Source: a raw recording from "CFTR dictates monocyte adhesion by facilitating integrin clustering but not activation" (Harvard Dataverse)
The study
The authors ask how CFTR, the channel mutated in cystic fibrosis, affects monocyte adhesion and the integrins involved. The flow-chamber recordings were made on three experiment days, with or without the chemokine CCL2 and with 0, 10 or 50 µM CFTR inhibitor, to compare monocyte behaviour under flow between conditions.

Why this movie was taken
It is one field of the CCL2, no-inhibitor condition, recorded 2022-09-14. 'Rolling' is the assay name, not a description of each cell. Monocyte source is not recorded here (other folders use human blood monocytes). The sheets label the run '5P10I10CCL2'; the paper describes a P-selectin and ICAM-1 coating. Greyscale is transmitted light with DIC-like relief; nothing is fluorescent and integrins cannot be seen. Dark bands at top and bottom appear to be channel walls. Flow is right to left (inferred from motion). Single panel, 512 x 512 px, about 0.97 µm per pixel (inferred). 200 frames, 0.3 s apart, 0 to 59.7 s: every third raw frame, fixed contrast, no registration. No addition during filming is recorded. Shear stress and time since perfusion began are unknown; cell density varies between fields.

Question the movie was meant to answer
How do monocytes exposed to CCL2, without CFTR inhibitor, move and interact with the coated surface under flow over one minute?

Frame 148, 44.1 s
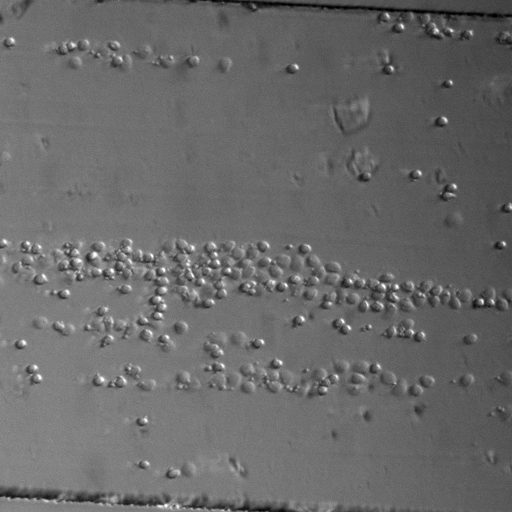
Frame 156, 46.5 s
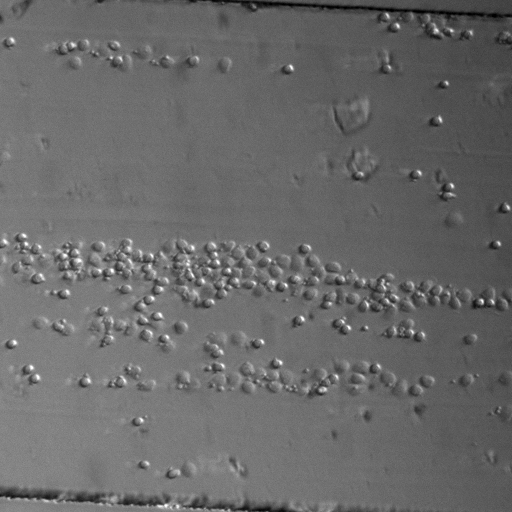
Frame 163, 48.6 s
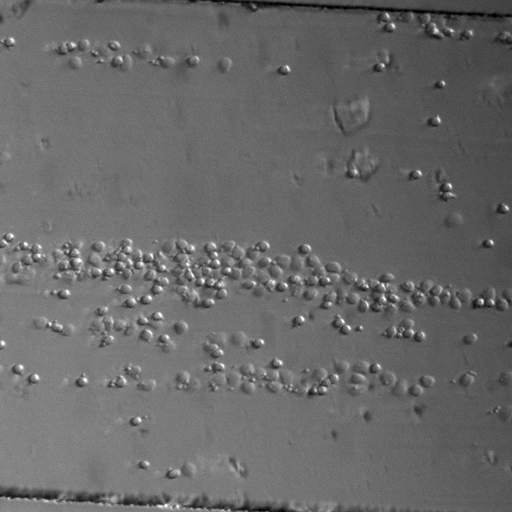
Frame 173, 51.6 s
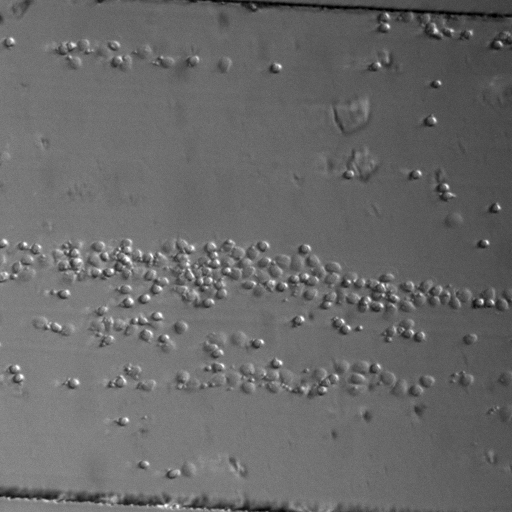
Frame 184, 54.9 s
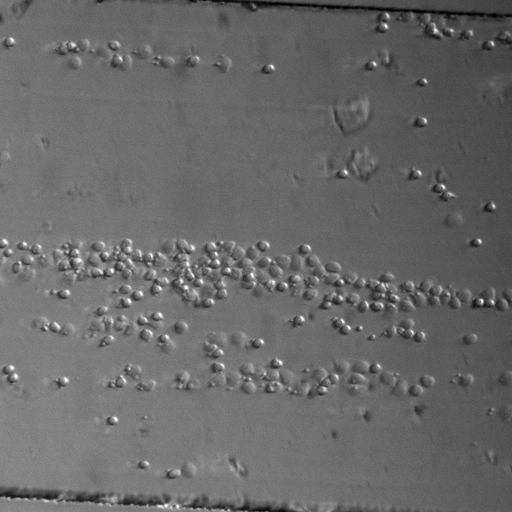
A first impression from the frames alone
A second roller appears to leave a small granule behind, stuck to the floor. The notes report one granule in a roller's wake at 57.9 s, near the lower band. A separate case seems to occur earlier. The lone roller that crosses the open floor below the bands uncovers a small granule at about 46.5 s. The granule keeps its place as the cell moves on, and is still there at 54.3 s, well upstream of the cell. I see nothing at that spot in the sampled frames before the roller arrives (30.6-40.8 s); the older dark smudge nearby lies beside the track. Two rollers doing this makes chance debris less likely. Inference: cells may shed membrane, such as ripped tethers, microvillus tips or retraction-fibre remnants, or hand a bound platelet to P-selectin or ICAM-1. Shed material could carry PSGL-1 or integrins and mark the path for later cells.

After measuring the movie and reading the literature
Rolling monocytes drop small carried granules
In this movie, two of two granules found behind rolling white blood cells had ridden on the cell before being left on the sticky floor; one vanished after about 12 seconds, and what the granules are is unknown.

What could not be tested comes first: identity (no label), the excess of granules behind cells over roller-free areas (no matched or shuffled control), and any response of later cells.

A lone monocyte crosses open coating below the bands and leaves a small granule. The floor there is blank before it arrives, so this is not old debris being uncovered. The granule is first seen on the cell, not in its wake: it shows on the upper flank at about frame 126, keeps a fixed offset while the cell advances 13 px, sticks at about frames 143-147, and is passed by. It is about 2-3 µm wide and still. It vanishes between frames 185 and 186, with the cell about 32 µm away: a stay of about 12 s. The other granule in this movie was also carried first, making 2 of 2.

Similar granules appear behind passing cells in 4 of 5 other movies, with and without CCL2 and with inhibitor. By one unblinded eye, about 23 of 46 candidates were clean, including the two here. The other half were pre-existing, displaced, creeping or parts of cells, and the automatic flag called 22 of 35 cell-free at onset. So repetition is likely, but rates and condition effects are not established. The no-CCL2 fields also hold many granules already on the floor, some moved by cells rolling over them: part of this is redistribution of debris.

The identity is open. Size and that loose pool favour a carried platelet or fragment (inference, about 50%). The monocyte's own membrane, as tether or sling material, remains a rival (about 30%): projections arrive at the cell's front, as published slings do. Evidence is mixed. Only 1 of 3 front projections came with a clear speed-up, no filament is resolved, no jump followed the granule's loss, and over 12 deposits the cell was slower in 5, faster in 5 and unchanged in 2. A particle caught from the flow just before frame 126 is not excluded. The constant offset counts against rigid attachment to a rotating surface, so also against a simple carried-platelet picture.

The observation is confirmed. The interpretation is supported only as far as transfer from cell to floor; shedding of membrane, PSGL-1 or integrin cargo, and marking of a path are untested. The record does not mention it; the source paper could not be opened. The nearest opened paper describes rolling neutrophils leaving tether pieces. What remains is a compact body carried, then dropped, by a monocyte: a new case of a known kind, mainly useful as a caution about debris in such assays.

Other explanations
1. The monocyte's own membrane: tether anchor, sling or bleb (about 30%). For: three front projections in this cell, the third with a speed-up to 5.7 µm/s; slow cell just after the granule sticks. Against: only 1 of 3 projections came with a clear speed-up (the mean went 2.05 to 2.50 and 3.39 to 3.68 µm/s at the other two); no filament is resolved; the cell's fast phase before the granule vanished was not followed by a jump (2.95 µm/s); and across 12 deposits the cell was slower just after deposition in 5, faster in 5, unchanged in 2.
2. A free particle caught from the flow just before frame 126 and then set down (about 15%). No granule is seen on the cell at frames 122-124 or over most of the previous 40 frames. Not excluded at 0.3 s sampling.
3. Debris already on the floor and uncovered: refuted for the main case (blank floor, then motion with the cell). It explains several candidates elsewhere.
4. Optical artefact, drift or the dark smudge: refuted. The smudge near (143,431) stays put and separate; the granule has its own relief and sharp start and end.

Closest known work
Nearest: PMC8230032 (opened, passages), review of neutrophil tethers. Tethers break at the anchor (cell jumps) or along their length, leaving pieces (ENDS) on the surface; slings swing to the front and reattach. Same: a rolling leukocyte leaves a piece behind. Differs, and what is left as new: here a compact unlabelled body rides on a monocyte first, is set on P-selectin/ICAM-1 (coating per the paper's description), and in one case is lost after 12 s.
PMC4928115 (opened, passages): mouse neutrophils on P-selectin; tethers 2-30 µm, about 15% of breaks give slings, each break gives a microjump. Passages read do not report deposited granules.
PMC3656870 (abstract only): tethers in monocytic THP-1 cells on VCAM-1 with MCP-1; no deposit described there.
PMC7806483 (abstract only): trails left by migrating, not rolling, neutrophils.
Platelet-bearing leukocytes: checks returned monocyte-platelet aggregate papers, none in the listing showing a rolling monocyte setting a platelet down; the search is limited to open papers.

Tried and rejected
A loose detector gave 1328 candidates in the main movie, mostly parts of cells; rejected. A stricter one found exactly the two known granules there (positive control), but admitted pre-existing or displaced granules elsewhere. Its automatic flag marked 22 of 35 candidates in the first five movies as having no cell at onset, which goes against the cell-linked reading; by eye several of these had a cell just before, others were old, creeping or part of a cell. I had no blinded or time-shuffled control, so an excess behind cells over chance is not shown statistically. The idea that deposition brakes the cell failed (5 slower, 5 faster, 2 unchanged of 12).
Not run: granules per µm of track against equal roller-free areas; raw 10 frames/s. No labels exist. CCL2 or inhibitor effects cannot be claimed: density and debris differ between fields, and crowded bands hide granules in CCL2 fields.
Could the data format have produced it? Every third raw frame, one fixed contrast, no averaging: this cannot create a 20-frame fixed spot, but hides events under 0.3 s. A single transmitted-light view does not give height, and the bright cell highlight can hide a granule, so 'on the cell' means moving with it in the image.

